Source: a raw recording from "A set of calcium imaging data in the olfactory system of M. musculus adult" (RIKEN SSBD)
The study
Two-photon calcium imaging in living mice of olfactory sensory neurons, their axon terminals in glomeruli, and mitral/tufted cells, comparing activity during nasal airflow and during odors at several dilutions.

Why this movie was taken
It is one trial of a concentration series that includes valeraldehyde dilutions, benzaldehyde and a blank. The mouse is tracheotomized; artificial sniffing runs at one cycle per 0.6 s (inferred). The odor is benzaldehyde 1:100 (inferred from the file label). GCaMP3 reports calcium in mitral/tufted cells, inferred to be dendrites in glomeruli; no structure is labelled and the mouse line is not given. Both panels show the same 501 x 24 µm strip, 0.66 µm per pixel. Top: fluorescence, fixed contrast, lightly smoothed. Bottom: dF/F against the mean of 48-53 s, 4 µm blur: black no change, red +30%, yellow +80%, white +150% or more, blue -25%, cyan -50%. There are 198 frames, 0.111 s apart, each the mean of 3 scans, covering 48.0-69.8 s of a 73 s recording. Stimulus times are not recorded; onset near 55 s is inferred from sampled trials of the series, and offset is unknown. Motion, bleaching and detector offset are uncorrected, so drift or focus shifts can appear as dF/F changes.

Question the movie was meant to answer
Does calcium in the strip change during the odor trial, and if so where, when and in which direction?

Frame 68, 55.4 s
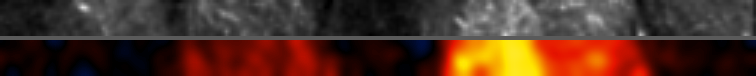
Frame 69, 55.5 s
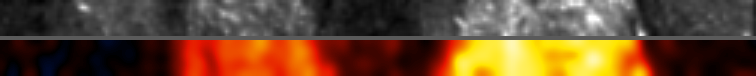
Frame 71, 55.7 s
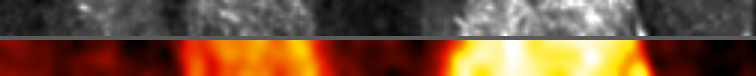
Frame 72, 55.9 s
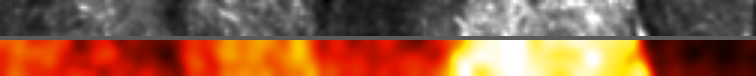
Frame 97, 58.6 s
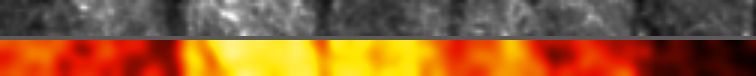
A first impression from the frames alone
One glomerulus overshoots past 150% and collapses within about 1.4 s while its direct neighbour keeps pulsing. Seen: the patch saturates the scale near 56.3 s, is about 70% at 57.3 s and 25-35% from 57.7 s, then shows almost no sniff rhythm, across a sharp border from a neighbour still pulsing near 100%. The other glomeruli stay high, so odor was still present. Inference: ordinary gradual adaptation would leave shrinking pulses, as in the first responder. Loss of both mean and rhythm may instead reflect strong recruited inhibition, depolarization block of the most strongly driven sensory neurons, or depletion of transmitter release. Sensory depolarization block is speculative but predicts that the strongest peak collapses fastest.

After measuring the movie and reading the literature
One glomerulus answers an odor only briefly
In one patch of a mouse's olfactory bulb, activity surges for about three sniffs of a strong odor and then largely shuts down while neighbouring patches keep responding, and the same patch does this again with another odor.

The cause is untested: no sensory terminals, voltage, receptor block or repeats are available. What is seen is a phasic response of one glomerulus (E), in 3 of 4 odor trials of one mouse.

Glomeruli are the bulb units where sensory axons meet mitral/tufted dendrites. With benzaldehyde 1:100, E surges to at least 190% at 56.2 s and falls to 28% at 58.07 s, then stays near 19%. Its neighbour D is still at 90% near 58 s, and glomeruli B and C pulse until odor offset near 61.3 s. Fibres and neuropil in E fall together, with a sharp border. Drift is at most 0.2 px. Averaging three scans, blurring and clipping could flatten the peak but not create the collapse: never-clipped pixels give the same late/early ratios in the three strong trials.

One part needs correcting. E lacks clear sniff rhythm before odor in this trial, so its later lack of rhythm is a return to its usual state after about three pulsing sniffs.

E collapses again in 2 of 3 other odor trials: late/early ratio 0.20 and 0.21 at valeraldehyde 1:100 and 1:300. At 1:2700 it keeps 0.61; the blank (1 of 1) shows no odor response. Half-fall comes 1.22-1.77 s after onset, so there is no fixed clock.

The block prediction, that the strongest peak collapses fastest, fails across glomeruli: F peaks at 175-177% and keeps 76-85%. Of four glomeruli comparable at valeraldehyde 1:100 and 1:300, two (B, D) are more transient at the weaker dose, one (E) is unchanged and one (F) is less transient. The first two favour recruited inhibition; F, and E at 1:2700, favour sensory adaptation. E also shows no undershoot after odor, though D does. Fluorescence staying raised at 1:100, possibly lingering odor, and trial order may confound dose. I therefore put inhibition at about 40%, ordinary adaptation or release depression at 38% and sensory block at 12%; these are near ties, not a verdict.

The phenomenon is of a known kind. The nearest paper opened, PMC8059884, shows adapting glutamate responses and weakened sniff coupling at higher concentration, varying between glomeruli. Bulb output adapts more than input (PMC8474650), and inhibition explains non-monotonic output (PMC11908152). Left as new is only the reversed dose order in two glomeruli, provisional.

The likely source, Iwata et al. 2017, could not be opened; the file name suggests Figure 6/S6, but whether the collapse is discussed is unknown. Imaging sensory terminals in the same glomerulus, and blocking GABA receptors across repeated, randomized dilutions, would decide the cause.

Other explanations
1. Ordinary adaptation of sensory neurons, or release depression, without block (about 38%). For: E keeps 61% at 1:2700 against 14-21% at stronger stimuli; F's dose order fits; glutamate imaging shows more adaptation and less sniff coupling at higher dose. Against: B and D at 1:300 against 1:100, although these are small responses near airflow baseline.
2. Sensory depolarization block (about 12%). For: within E, strong trials collapse and the weakest does not. Against: the general rule 'strongest peak collapses fastest' fails in F, B and D, and within valeraldehyde E falls faster at 1:300 (1.22 s) than at 1:100 (1.55 s). Not excluded in E, because mitral/tufted calcium is not sensory voltage.
3. Mitral/tufted depolarization block (about 3%). Against: it should hold dendritic calcium up (established knowledge, not tested).
4. Motion, focus, bleaching, clipping or display processing (about 2%). Against: drift at most 0.2 px, neighbours unaffected, repeats, same ratios in never-clipped pixels.
5. Odor delivery failing early (about 1%). Against: B and C keep pulsing until about 61.3 s.
6. Other (about 4%).

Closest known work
Nearest: PMC8059884 (opened): glutamate onto mitral/tufted dendrites, artificial inhalation, concentration series. Same: sniff-locked responses at low dose become highly adapting at higher dose, glomerulus by glomerulus (Fig. 4A,B by caption), with less inhalation coupling; glutamate and mitral/tufted calcium dynamics agree. Left as new: only that 2 of 4 comparable glomeruli here (B, D) were more transient at the weaker dose, and even this is provisional since that paper reports high variability.
PMC8474650 (opened): output adapts more than sensory input, heterogeneously. Differs: repeated pulses, not within one presentation.
PMC11908152 (opened): sensitive mitral/tufted glomeruli are often non-monotonic in concentration, explained by inhibition. Differs: response size, not time course.
PMC8369031 (review, opened): sensitive sensory neurons may signal only the onset of a sniff sequence; in vivo terminal imaging is mostly tonic, with Lecoq 2009 the exception.
PMC6666444 (Lecoq 2009, 'Peripheral adaptation codes for high odor concentration in glomeruli'; tried in a check, not open; title only): by title a close precedent for the sensory-adaptation rival.
PMC4585128 (abstract opening only): habituation after long odor; its title attributes it to reduced peripheral input.

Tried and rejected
Drift, duplicate frames and saturation as causes: rejected. A fixed collapse time: rejected, since half-fall ranges 1.22-1.77 s after onset. Peak size as a general predictor of collapse: Spearman -0.32, p 0.23 over 16 pairs, 0.0 without E; pairs are not independent, and the sign with E included is the one block predicts. The exponential fit for Val100 was unusable (tau 1.83 with negative offset), so an abrupt end of drive is argued only for Bz100 (0.42 s) and Val300 (0.48 s), and the latter is slower than most offset decays. Linear deconvolution is illustrative, as GCaMP3 is nonlinear; it leaves some late drive in E. Spontaneous events in E (0.28 at 60.7 s in the blank) are far smaller than the odor peak. The blank also shows 1.67 Hz rhythm in E of 0.085 against an off-frequency maximum of 0.064, so E can follow airflow weakly. A guessed PMC id opened an unrelated paper and was discarded.

